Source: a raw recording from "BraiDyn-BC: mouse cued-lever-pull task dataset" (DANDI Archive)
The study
The collection was made to relate cortex-wide activity to movement and to changes in behaviour while 25 water-restricted, head-fixed mice learned over 15 sessions to pull a lever after a tone. The same mice were also imaged at rest and, after training, under anaesthesia during sensory stimulation.

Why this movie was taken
It is one of the sensory sessions, an unselected excerpt. A 156-day-old female (VGluT1-Cre::Ai162) expresses GCaMP6s in excitatory neurons; wide-field imaging through the intact skull reports population calcium, not single cells. Left panel: blue-excited fluorescence, fixed contrast. Right panel: blue minus violet dF/F, which reduces blood-flow signals (some remain on vessels), against each pixel's 25th percentile in the clip, from -4.5% (black) to +25.7% (white). Olfactory bulbs at top, visual cortex at bottom, left hemisphere on the left; the picture may be rotated or mirrored. Stimuli: white noise 3.8-4.8 and 43.9-44.9 s; right whisker pad 14.4-15.4 and 54.8-55.8 s; light to the left eye 35.1-36.1 s. The clip runs 0-59.4 s in 199 frames, about 0.3 s apart, each averaging 9 raw frames, so faster changes are blurred. No spatial scale or behavioural video.

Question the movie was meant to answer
Does cortical activity change around each type of stimulus, where and when, and what happens between stimuli?

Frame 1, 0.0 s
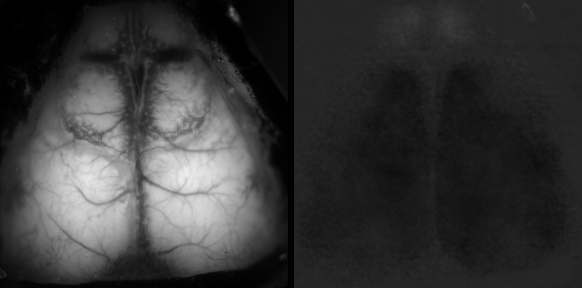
The dorsal cortex of an anaesthetised mouse is in a quiet moment, its excitatory neurons collectively near or slightly below their low reference level. In the dF/F map both hemispheres sit a little darker than the surround outside the brain, which marks roughly zero change, and no area stands out. The olfactory bulbs are marginally brighter, perhaps from their own activity or incompletely removed blood signal.

Glutamatergic neurons carry GCaMP6s, which brightens when spiking and synaptic drive let calcium in. Each pixel pools many cell bodies, dendrites and axons, mostly superficial, and the sensor's slow decay outlasts the spikes. The raw fluorescence shows both hemispheres strongly labelled, crossed by haemoglobin-absorbing surface vessels and divided by the midline sinus.

Sound, whisker and light signals reach cortex through the thalamus, with whisker and much visual input crossing the midline. The stimuli therefore test auditory cortex at the lateral edge, the barrel field opposite the stimulated whiskers, and posterior visual cortex opposite the lit eye. Under anaesthesia, cortex in other work often alternates between silent down states and spreading up states, so evoked responses must be separated from spontaneous waves. This low, uniform map before any stimulus fits a down state, but one frame cannot establish it.

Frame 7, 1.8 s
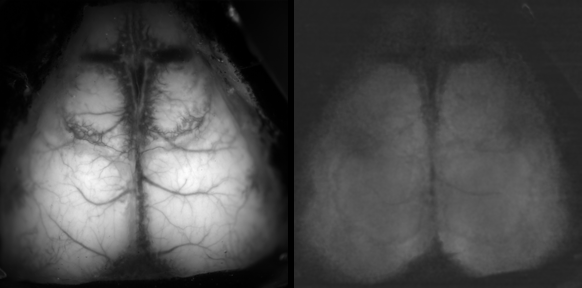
The cortex has spontaneously switched from silence into a widespread active state, two seconds before the first sound. Calcium kept falling over most of both hemispheres until about 0.9 s, lowest in a medial parietal patch on the left, as expected when firing stops and calcium is cleared while GCaMP6s slowly releases it. Paired anterolateral frontal territories were an exception, rising to about 1% above baseline at 0.3-0.6 s and fading again by 0.9 s, so the silence was not complete. From 1.2 s the general trend reversed, and by 1.8 s frontal to visual cortex sits several percent above baseline on both sides. This supports the earlier down-state reading and suggests an up state, in which recurrent excitation and thalamic input recruit pyramidal neurons together.

Recruitment was nearly synchronous but uneven: an oblique band of left, probably somatosensory, cortex lagged at 1.2 s, with weaker delays in right lateral and posterior cortex, and traces of the anterior lag persist. Callosal or shared thalamic drive could coordinate the hemispheres, but 0.3 s averaging hides where the wave began. The rise is too rapid and widespread to be mainly blood flow; dark vessels and midline sinus contribute little neuronal signal.

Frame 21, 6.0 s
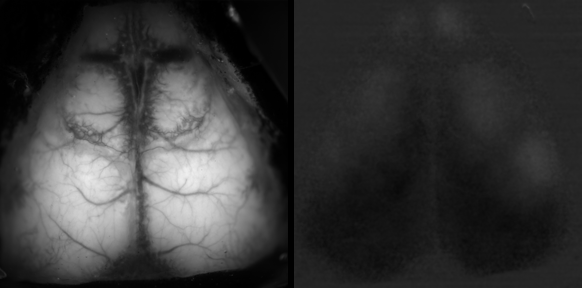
The cortex finished its first up state, fell silent, then ran a second bilateral wave that overlapped the noise burst and is now ending. The first wave peaked near 2.1 s, highest in medial parietal and right lateral cortex. By 3.3 s firing had largely stopped, leaving only a right lateral remnant.

The second wave began before 3.9 s: averaged over about 3.6-3.9 s, posterior and midline cortex had already risen by some 3%, while lateral frontal and anterior somatosensory areas were still falling. These joined by 4.5 s and peaked near 5.1 s. Posterior cortex also quieted first, so at 6.0 s it lies below baseline while frontal patches and a right lateral focus persist. This suggests a back-to-front wave, ending perhaps through adaptation, inhibition or synaptic depression.

The noise came on only at 3.8 s, at the end of that averaging period, so the wave probably started without it. No distinct auditory focus led, and a similar wave arose without sound two seconds earlier; sound could at most have added to a wave already under way. The right olfactory bulb brightened with the wave, from about 1% to nearly 3%, and remains slightly raised, so its signal is not independent of cortex here.

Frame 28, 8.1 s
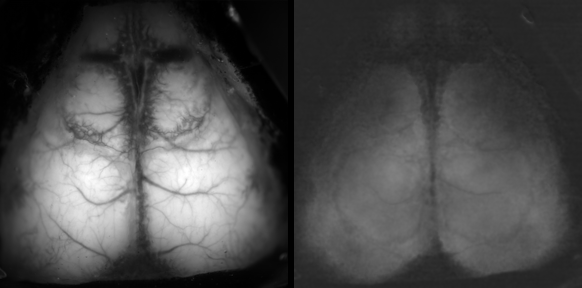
The cortex completed its silence and then launched a third bilateral up state with no stimulus, about 2.7 s after the noise ended. Frontal firing stopped by about 6.6 s, and the right lateral focus faded last, leaving only a trace at 7.2 s.

Medial parietal cortex reached its low first, by 6.6 s, and was already recovering at 7.2 s while visual cortex stayed silent. By 7.5 s it formed two mirror-image foci, the left stronger. Activity filled posterior and lateral cortex by 7.8 s and medial frontal cortex by 8.1 s, with right anterolateral cortex lagging. Early silencing may have let these neurons recover from adaptation sooner, so they ignite first; callosal or shared thalamic drive could pair the two sides. Bright, heavily labelled tissue might exaggerate the swing, but not its lead.

This wave's similar back-to-front course strengthens the possibility that the sound-time wave was coincidental. The olfactory bulbs barely followed either phase.

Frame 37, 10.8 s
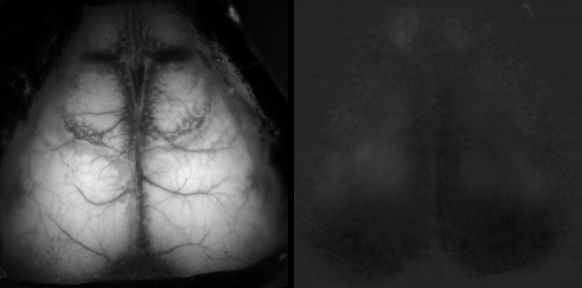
The third spontaneous up state ran its full course with no stimulus, and the cortex is silent again. Calcium peaked near 9.0 s in parietal, posterior and lateral cortex, while anterolateral frontal cortex still lagged, especially on the right. Activity reached more of that region by 9.6 s, when medial posterior cortex was already falling. By 10.2 s visual cortex was quiet, leaving mainly lateral somatosensory bands and weak frontal signal. Early-recruited territory thus tended to shut down first, as if each local network sustains firing for a limited time before adaptation, inhibition or synaptic depression ends it.

At 10.8 s visual cortex lies below baseline on both sides, consistent with continued calcium clearance. A faint left medial parietal patch, more medial than the preceding lateral band, gained about 1% in the last 0.3 s while its right partner kept falling. Leftover calcium would only decline, so this is probably a weak local reignition. The left olfactory bulb brightened gradually with the wave and peaked near 9.9 s, almost a second after cortex, before starting to fade. It therefore seems to follow the cortical cycle with a delay, through its own activity or residual blood signal.

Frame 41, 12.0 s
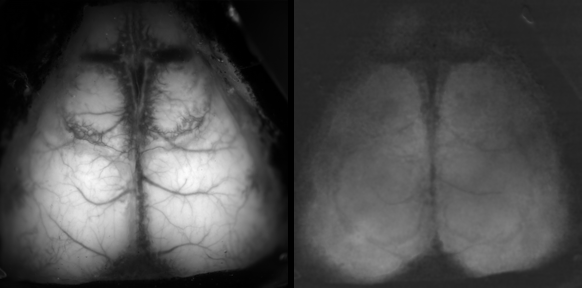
The cortex has launched a fourth bilateral up state, 2.4 s before the first whisker stimulus, so it is again spontaneous. The left medial parietal patch faded by 11.4 s instead of growing, so that weak local activity failed to spread.

This wave began elsewhere: mirror-image medial posterior areas, probably retrosplenial and medial visual cortex, rose at 11.1 s while lateral visual cortex was still below baseline. Anterolateral frontal bands, the left more, began to rise at the same time. By 11.4 s posterior activity had spread laterally and the frontal bands had strengthened, leaving parietal and somatosensory cortex quiet between them. That gap filled by 11.7 s, and most of both hemispheres rose further by 12.0 s, strongest in left posterolateral cortex.

Posterior cortex, silenced early, restarting early fits recovery from adaptation. The frontal bands do not: they lagged last time, so ignition sites vary. Long-range cortical connections or shared thalamic drive could start distant areas together, or a wave could cross between them too quickly or weakly to resolve here.

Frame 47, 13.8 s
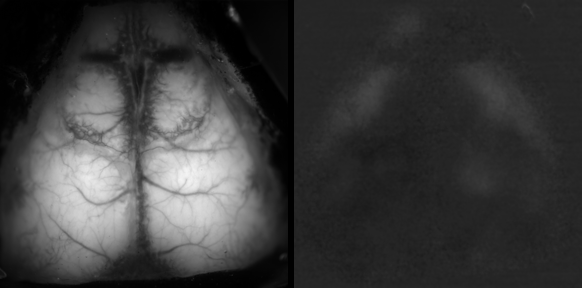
The fourth up state has peaked and collapsed, leaving most of the cortex silent about 0.6 s before the whisker stimulus. Calcium peaked near 12.3 s, strongest in posterolateral cortex on both sides, while anterolateral frontal cortex was still weak. Most of the cortex then dimmed together between 12.6 and 13.5 s, a decline paced partly by GCaMP6s decay, so firing probably stopped earlier than the signal suggests.

Mirror-image anterolateral bands instead gained calcium as the rest fell, from about 3% at 12.3 s to nearly 6% at 13.2 s, and still stand out at 13.8 s. That rise means fresh, late firing rather than slow clearance. Their dip at the general peak shows that the early frontal activity was brief or weak and that fuller recruitment came late, again giving a back-to-front sequence. A right parietal or somatosensory patch also outlasts its surroundings without a clear left partner, so bilateral coupling is not strict; sustained firing or slow calcium clearance could explain it.

The left parietal and somatosensory cortex now lies slightly below baseline, a favourable background for detecting a response to right whisker stimulation. The left olfactory bulb remains slightly raised.

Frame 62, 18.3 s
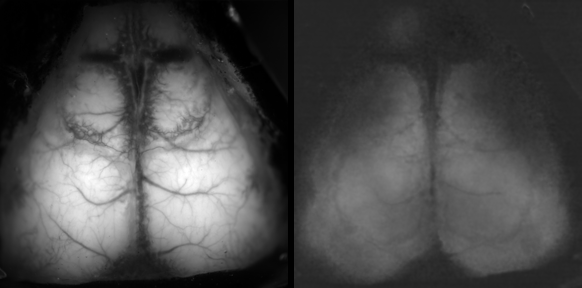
The cortex was silent, about 2% below baseline on average, as the whisker stimulus began, and within about 0.5 s produced a bilateral up state. By 15.3 s both hemispheres were active, strongest in parietal and medial posterior cortex, with somatosensory cortex also clearly active while lateral visual cortex lagged on both sides, unlike the posterior-first waves before it.

At 15.6 s a compact focus in left lateral somatosensory cortex, in the expected barrel region opposite the stimulated whiskers, stood about 3.5% above its right partner, the largest bias to the left seen there so far. The left side held calcium longest as the wave ended and was still the less silent side at 16.8 s. Thalamic whisker input probably drove extra firing there, and may have triggered the wave; whisker deflection can start up states under anaesthesia in other work (PMC4712264). However, another wave was due, and spontaneous waves also left one-sided remnants.

A sixth up state then arose without a stimulus. Midline and medial posterior cortex led at 17.4 s, and by 18.3 s activity filled parietal and posterior cortex while anterolateral frontal cortex lagged, restoring the back-to-front pattern. Both olfactory bulbs brightened during the stimulus wave, peaking near 15.6-15.9 s just after cortex, and faded with the silence, so they again followed it with a short delay.

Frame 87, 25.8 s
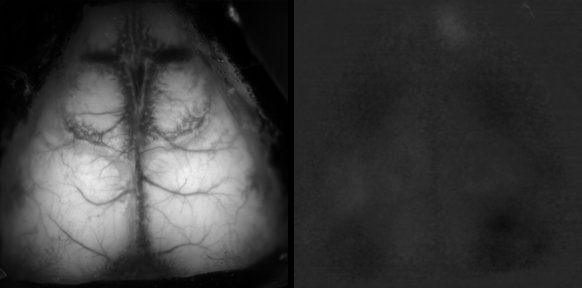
The cortex ran two strong spontaneous up states and a weaker third, then fell silent again; no stimulus occurred here. The sixth wave was strong by 19.5 s, especially in posterolateral cortex, while anterolateral frontal cortex lagged. As posterior cortex fell, right visual cortex briefly outlasted left by about 3-4%, a one-sided bias arising without light. Anterolateral frontal and lateral somatosensory bands meanwhile gained calcium and were the most active areas by 21.3 s.

The seventh state grew from these bands without an intervening silence, spreading through parietal cortex to lateral visual cortex, which joined last, so this wave ran roughly front to back. It peaked near 22.5 s. Anterolateral frontal cortex, first active, also shut off first and was below baseline by 23.4 s while paired lateral visual foci persisted, as local adaptation would predict.

Near-silence came at 24.0 s, but an eighth, weaker bilateral wave followed, strongest parietally (about 9% at 24.9 s) and barely recruiting right lateral visual cortex. That area is lowest at 25.8 s. It probably stayed adapted after two strong waves, though a thalamic difference is possible. The right olfactory bulb rose as this wave passed, while the left has lost its earlier raised signal, so the bulbs can vary separately from each other.

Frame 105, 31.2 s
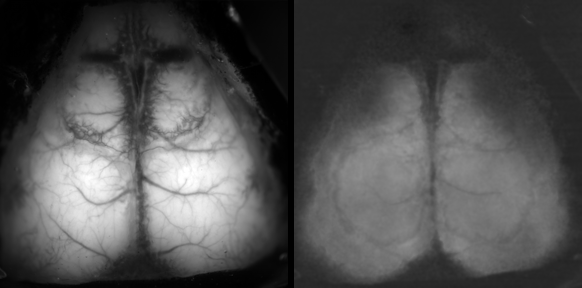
The cortex ran a partial up state, fell into deep silence, then began a tenth wave that started in front, all without a stimulus. Anterior and parietal cortex led the ninth wave at 26.7-27.0 s, and by 27.6 s it filled parietal, somatosensory and medial frontal cortex on both sides. Lateral visual cortex reached only about 1% and was below baseline again by 28.5 s, so it was weakly recruited.

Silence deepened by 29.4 s, most of all posteriorly. From 29.7 s paired frontal and lateral somatosensory territories reactivated while parietal and visual cortex were still at their lowest; at 30.3 s they were strongly active and lateral visual cortex was still silent. By 31.2 s parietal and visual cortex are strongly active and anterolateral frontal cortex has fallen to about half its peak. This suggests front-to-back travel, as in the seventh wave, though two separate ignitions are possible. Anaesthetised mouse cortex shows recurring slow-wave motifs of both kinds in other work, from somatosensory toward visual cortex and from visual toward motor cortex (PMC5401891).

Posterior networks, having fired little in the ninth wave, may have recovered more fully from adaptation, favouring this strong response. The right bulb has fallen to about 1%, and the left is slightly below baseline.

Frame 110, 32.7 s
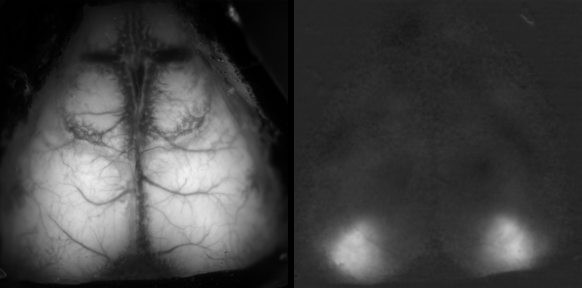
The tenth wave has ended nearly everywhere, but paired lateral visual areas kept firing and intensified while the rest of the cortex fell silent. The wave peaked near 31.5 s without re-recruiting anterolateral frontal cortex. From 31.8 s calcium rose further in a visual focus on each side, the left slightly ahead, and by 32.4 s both exceeded the wave's own peak. They remain strong at 32.7 s, with surrounding cortex near or below baseline. Their rise against a falling background indicates fresh firing rather than slow GCaMP6s decay.

The compact, mirror-image foci suggest area-specific drive, probably recurrent excitation within visual cortex, coordinated by callosal or shared thalamic input. The seventh wave left foci in similar territory, so this network may be prone to outlast its neighbours. Fuller recovery after weak recruitment in the eighth and ninth waves could have helped.

The light comes only at 35.1 s, so visual cortex can activate focally and bilaterally without a listed stimulus. Focal visual activity alone will therefore not prove a light response; timing and a bias to the right hemisphere will matter.

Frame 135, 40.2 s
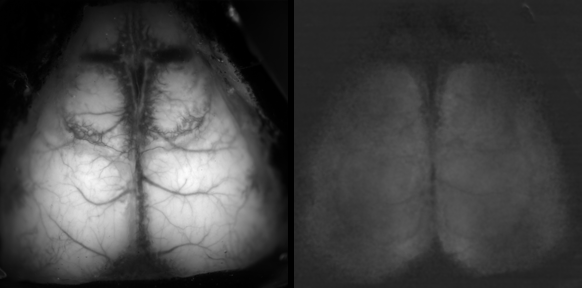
The cortex ran two more bilateral up states, the light falling on the first, and is starting a third. The visual foci kept strengthening to about 18% left and 20% right at 33.3 s, drawing back posterolaterally, and were still strong at 33.9 s while parietal cortex reached its deepest low, so these neurons must have kept firing.

The eleventh wave spread from 34.5 s, 0.6 s before the light, so it started spontaneously. During the light its course became one-sided: from 35.7 to 36.3 s left visual cortex fell with the rest while the right, opposite the lit eye, held on. The right focus stood up to 6% above its left partner, compared with 2-3% before the light and about 3% in the sixth wave. Retinal input through the thalamus probably prolonged right visual firing. Left-eye light favoured right visual cortex in two other mice of this collection, though not clearly in this mouse's other session. The prior right bias leaves a single presentation unproven.

The twelfth wave began in medial posterior and visual cortex at 36.6 s, peaked near 37.5 s and reached anterolateral cortex last. After silence at 39.3 s, midline and medial posterior cortex are leading another at 40.2 s. The left olfactory bulb fell almost 4% below baseline around the silence and recovered slowly, again trailing cortex.

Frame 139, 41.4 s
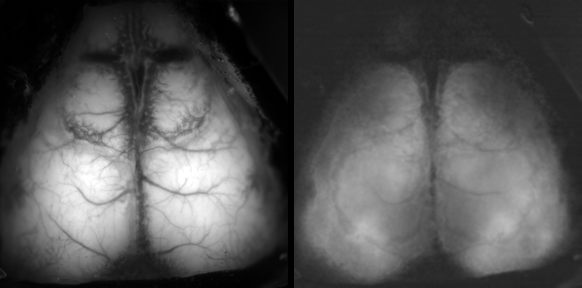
The thirteenth up state, only starting at 40.2 s, has grown strong, with paired lateral visual areas igniting late. Their initial weakness was therefore a delay.

Activity rose broadly by 40.5 s, including frontal and medial posterior cortex. Parietal and somatosensory cortex kept climbing, while medial posterior cortex levelled off and then dimmed slightly. Anterolateral frontal cortex dipped by 41.1 s, most clearly on the right, and has since regained its level. The visual foci emerged at 40.8 s and are now the strongest areas, at about 16%, just above the left parietal focus, so local networks set their own pace within one shared wave.

The foci lie in much the same territory as those before the light, and now recur over 5 s after it ended, with no listed stimulus. That supports an intrinsic tendency of this network, probably recurrent excitation paired by callosal or thalamic input, and further shows that focal visual activity alone is no evidence of a light response. Unlike the activity during the light, the two sides are now nearly equal.

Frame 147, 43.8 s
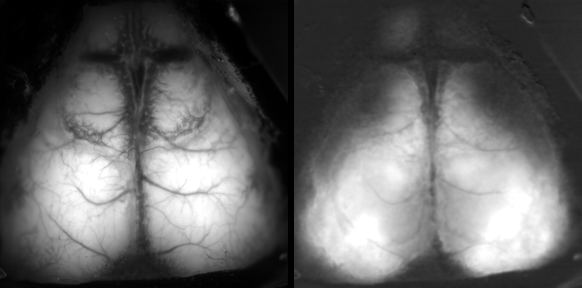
The cortex has not fallen silent since the thirteenth up state began. Instead its networks kept building and then posterior cortex surged without a listed stimulus, just before the second noise burst. Until 42.3 s parietal, somatosensory and anterolateral frontal cortex went on climbing, with paired parietal foci standing out, the left stronger, while medial posterior cortex dimmed after 41.7 s and the visual foci softened slightly after 42.0 s. From 42.6 s calcium rose again in all posterior areas. Both lateral visual foci now reach or exceed the top of the display range, near +25%, so their true peak is hidden, and parietal and medial posterior cortex are also strongly active.

Anterolateral frontal cortex fell from about 7% to 2% over the same surge, so the networks did not intensify together. Recurrent excitation probably reignited posterior cortex before inhibition or adaptation could silence it, and calcium from the new firing added to what GCaMP6s still held. This high starting level will make a sound response harder to isolate.

The left olfactory bulb brightened as posterior cortex surged, from about 1% to 4%, in keeping with a signal that follows strong cortical activity.

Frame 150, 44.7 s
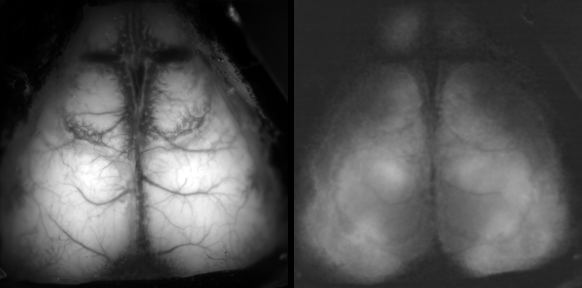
The posterior surge is collapsing during the second noise burst, so the cortex is probably shutting off firing rather than mounting a visible sound response. Calcium fell slightly by 44.1 s and then steeply across parietal, somatosensory and posterior cortex through 44.7 s. The smooth, shared decline suggests that adaptation and inhibition ended recurrent excitation, with GCaMP6s decay setting much of the pace. Anterolateral frontal cortex alone rose slightly at 44.7 s on both sides, as it did when earlier spontaneous waves ended, so this is not evidence of a sound response.

Visual foci lost most of their prominence, medial posterior cortex dropped lowest among posterior areas, and the left parietal focus is now strongest, with a weaker right partner. That focus may still be firing, or just clearing calcium more slowly.

No new lateral auditory focus appears, though falling calcium could mask a weak one. The steep fall began within about half a second of the noise, so sound may have helped end the surge, but activity this strong could have ended unaided.

The left olfactory bulb stays near 4%, which fits a response that trails cortex by several tenths of a second.

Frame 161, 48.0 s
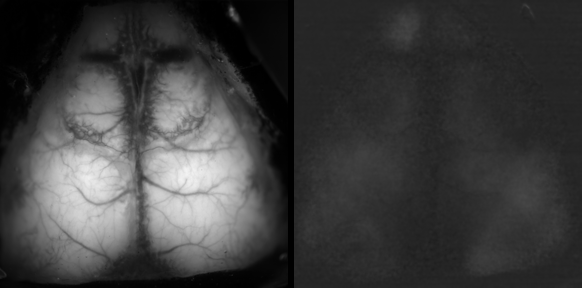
The cortex finished shutting off the posterior surge, then ran a fourteenth bilateral up state and is nearly silent again. Silence between the two was short and incomplete: at 45.3 s medial posterior cortex had fallen to about 2%, while parietal and lateral areas still held 4-7%.

Medial posterior cortex was already rising at 45.6 s and clearly active by 45.9 s, even as anterolateral frontal cortex dimmed further. The network that quieted first thus restarted early again, as recovery from adaptation would predict. Activity strengthened through 46.8 s, with left parietal and paired visual foci about equally strong at 14%, and anterolateral frontal cortex filled in only by 47.1 s, when medial posterior cortex was already falling. This is the familiar back-to-front course.

The wave began within about a second of the noise ending, so an offset or rebound response is possible, but no auditory focus led it. At 48.0 s a right lateral remnant persists, probably late firing or slow calcium clearance. The left olfactory bulb stayed raised but dipped between the waves, rose again to about 4% at 47.1 s and is fading, so it carries the cortical rhythm on a slower raised level.

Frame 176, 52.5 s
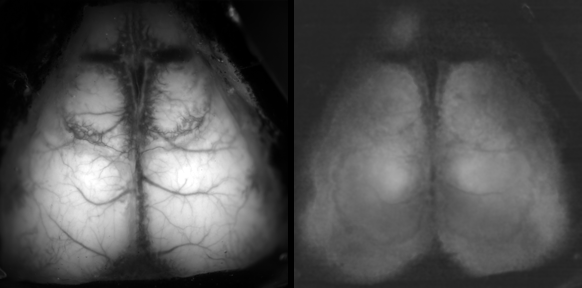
The cortex went through one of its longest, deepest silences and then began a fifteenth bilateral up state, with no listed stimulus. The right lateral remnant was gone by 48.6 s, so it was short-lived. Calcium kept falling to 50.1 s, reaching the display floor first in paired parietal patches. Those patches also began recovering first: at 50.4 s they and adjacent medial cortex had risen while frontal and lateral cortex stayed silent. As in the third wave, the network that falls furthest reignites early, perhaps because it has recovered most from adaptation.

Activity filled parietal and posterior cortex by 51.0 s and crested near 51.3 s in medial posterior and visual cortex, at about 8%. These areas then fell by almost half by 51.9-52.2 s while the paired parietal foci kept climbing, and posterior cortex is now rising a second time. The wave therefore contains two posterior bursts around sustained parietal firing. Anterolateral frontal cortex rose briefly near 51.3 s and strengthened only by 52.5 s, so its fuller recruitment was again late.

The parietal foci are now strongest, near 14%, the left more compact, with lateral bands on both sides. The left olfactory bulb dipped to about 2% in the silence and climbed to 4% with the wave, again following cortex.

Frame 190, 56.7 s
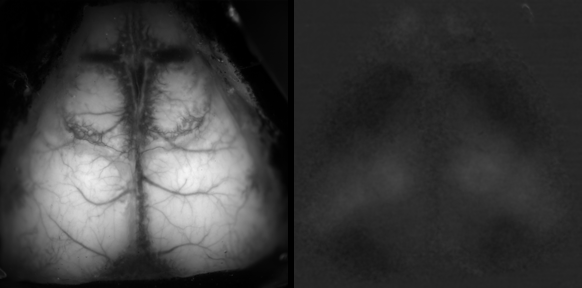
The cortex carried its fifteenth up state to a strong posterior peak, began shutting down before the second whisker stimulus, then became active again while the whisker pad was stimulated. Calcium filled visual cortex by 53.1 s and peaked near 54.0 s in the parietal foci and visual cortex on both sides, completing the second posterior burst. Anterolateral frontal cortex was already silent.

All posterior areas fell steeply from 54.3 to 54.9 s. By 55.2 s, during stimulation, the trend had reversed: parietal cortex rose from about 11% to nearly 15% by 55.8 s, lateral somatosensory cortex from 5% to 9%, and anterolateral cortex from baseline to 3%, while lateral visual cortex scarcely gained. Rising calcium means new firing. It came only 1.5 s after the previous peak, sooner than any earlier wave, and with the same weak visual recruitment as the wave during the first whisker stimulus. Thalamic whisker input therefore probably reignited these networks, although the seventh wave also grew from an unfinished one without a stimulus.

The rise was nearly equal on the two sides, so the compact left somatosensory bias after the first whisker stimulus was not reproduced. Activity fell as stimulation ended and had mostly collapsed by 56.7 s, leaving paired parietal remnants. The left olfactory bulb's long-raised signal has faded.

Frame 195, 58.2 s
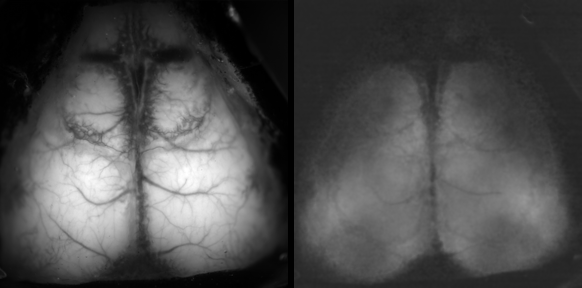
The cortex went fully silent about a second after the second whisker stimulus ended, then launched a sixteenth bilateral up state with no listed stimulus. By 57.0 s the parietal remnants had almost gone, and anterolateral frontal and lateral visual cortex lay lowest.

At 57.3 s paired posterolateral bands, just beside visual cortex, were the first to rise. Medial posterior to medial frontal cortex joined by 57.6 s, and most of both hemispheres by 58.2 s. Lateral visual areas still lag their neighbours, and anterolateral frontal cortex, especially on the right, is also late. These two deepest territories are therefore the last to recover, which weakens my 52.5 s idea that the network that falls furthest reignites early. Visual networks are perhaps still adapted after their strong firing near 54 s.

The delay and the strongest signal in right posterolateral cortex, on the same side as the stimulated whiskers, argue against a direct whisker response. Because this lateral start occurred without sound, lateral activity alone would not prove an auditory response either.

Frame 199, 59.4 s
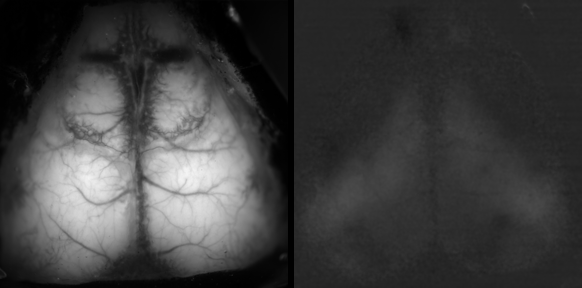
The sixteenth up state was brief. Calcium peaked near 58.5 s, then fell steeply across both hemispheres from 58.8 s, probably as adaptation and inhibition stopped recurrent firing. The lateral visual areas never caught up on either side, reaching only about 8% against 11-13% in the posterolateral bands, and the right then fell slightly sooner than the left. What I called a delay at 58.2 s was therefore weak recruitment of both, which fits incomplete recovery after the strong firing near 54 s.

The paired posterolateral bands rose first and now persist longest, continuing faintly toward medial parietal and frontal cortex. Early ignition therefore need not mean early shutdown, though slow calcium clearance could contribute. Part of the left olfactory bulb dipped below baseline as cortex quieted.

Over the clip, up states recurred every few seconds with varied starts and endings, and each stimulus met one. The strongest hints of specific responses were the compact left somatosensory bias after the first whisker stimulus, the parietal and somatosensory rise during the second, and the right visual bias during the light, each near the expected areas. The sounds left no separable response. With one or two presentations against this background, none of these is established.

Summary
Under anaesthesia, the excitatory networks of this mouse's dorsal cortex alternated between silence and bilateral up states, about sixteen in 59 s. Recurrent excitation, with callosal or shared thalamic drive, probably recruits both hemispheres together, and adaptation and inhibition probably end each state. GCaMP6s reports the pooled calcium with a lag.

From silence at 0.0 s, the first wave had spread by 1.8 s. Many waves ran back to front, with anterolateral frontal cortex late or weakly recruited, as at 8.1 s. The order was not fixed: waves grew from frontal and lateral bands near 21.3 and 30.0 s, and one began posterolaterally at 57.3 s. Shutdown also varied. Paired lateral visual areas intensified at 32.7-33.3 s while the rest was silent, and recurred around 37.5 and 41.4 s. Posterior cortex surged without an intervening silence by 43.8 s and was collapsing by 44.7 s. After a deep silence ending near 50.1 s, a two-crested wave peaked at 54.0 s, activity rose again during whisker stimulation, and a last wave was fading at 59.4 s.

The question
The movie answers partly. Between stimuli the answer is clear: large bilateral up states arise without any listed stimulus (1.8, 12.0, 24.9, 31.5 s). Activity also changed around every stimulus. Sound met a wave already rising by 3.9 s and a surge that collapsed by 44.7 s, with no distinct auditory focus. Both whisker stimuli were followed within about half a second by rises in parietal and somatosensory cortex with weak visual recruitment (15.0 and 55.2 s); the first left a compact bias to left lateral somatosensory cortex, about 3.5% and the largest there in the clip (15.6-15.9 s), but the second was nearly symmetrical. During light to the left eye, right visual cortex held on while the left fell, up to 6% apart (35.7-36.3 s), about twice any spontaneous bias there, although the wave began before the light with a smaller right bias. These are probable whisker and light contributions, not established ones. Many trials sorted by cortical state are needed.

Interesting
1. Lateral visual areas intensified as the rest fell silent (32.7 s). Visual networks may sustain firing independently, paired by callosal or thalamic input. I am confident of the event, unsure of its cause. Silencing one visual cortex or its thalamic input, with electrodes on both sides, would test this.

2. Recent activity may bias recruitment: visual cortex was weak in the ninth wave and strong in the tenth, then weak on both sides in the last after firing strongly near 54 s. Local adaptation could explain this, but confidence is low, with few waves and contrary cases. Longer recordings could test whether previous amplitude predicts the next; optogenetic activation could test causality.

3. The olfactory bulb signal, especially the left, followed the cortical waves with a delay of about 0.3-0.6 s, on top of slow drifts such as the raised level from about 44 to 55 s. Bulb neurons may share the rhythm through feedback from cortex, or residual blood signal may lag neuronal firing. I am moderately confident of the delay and unsure that it is neuronal. Bulb electrodes, respiration recording and GFP controls would help.

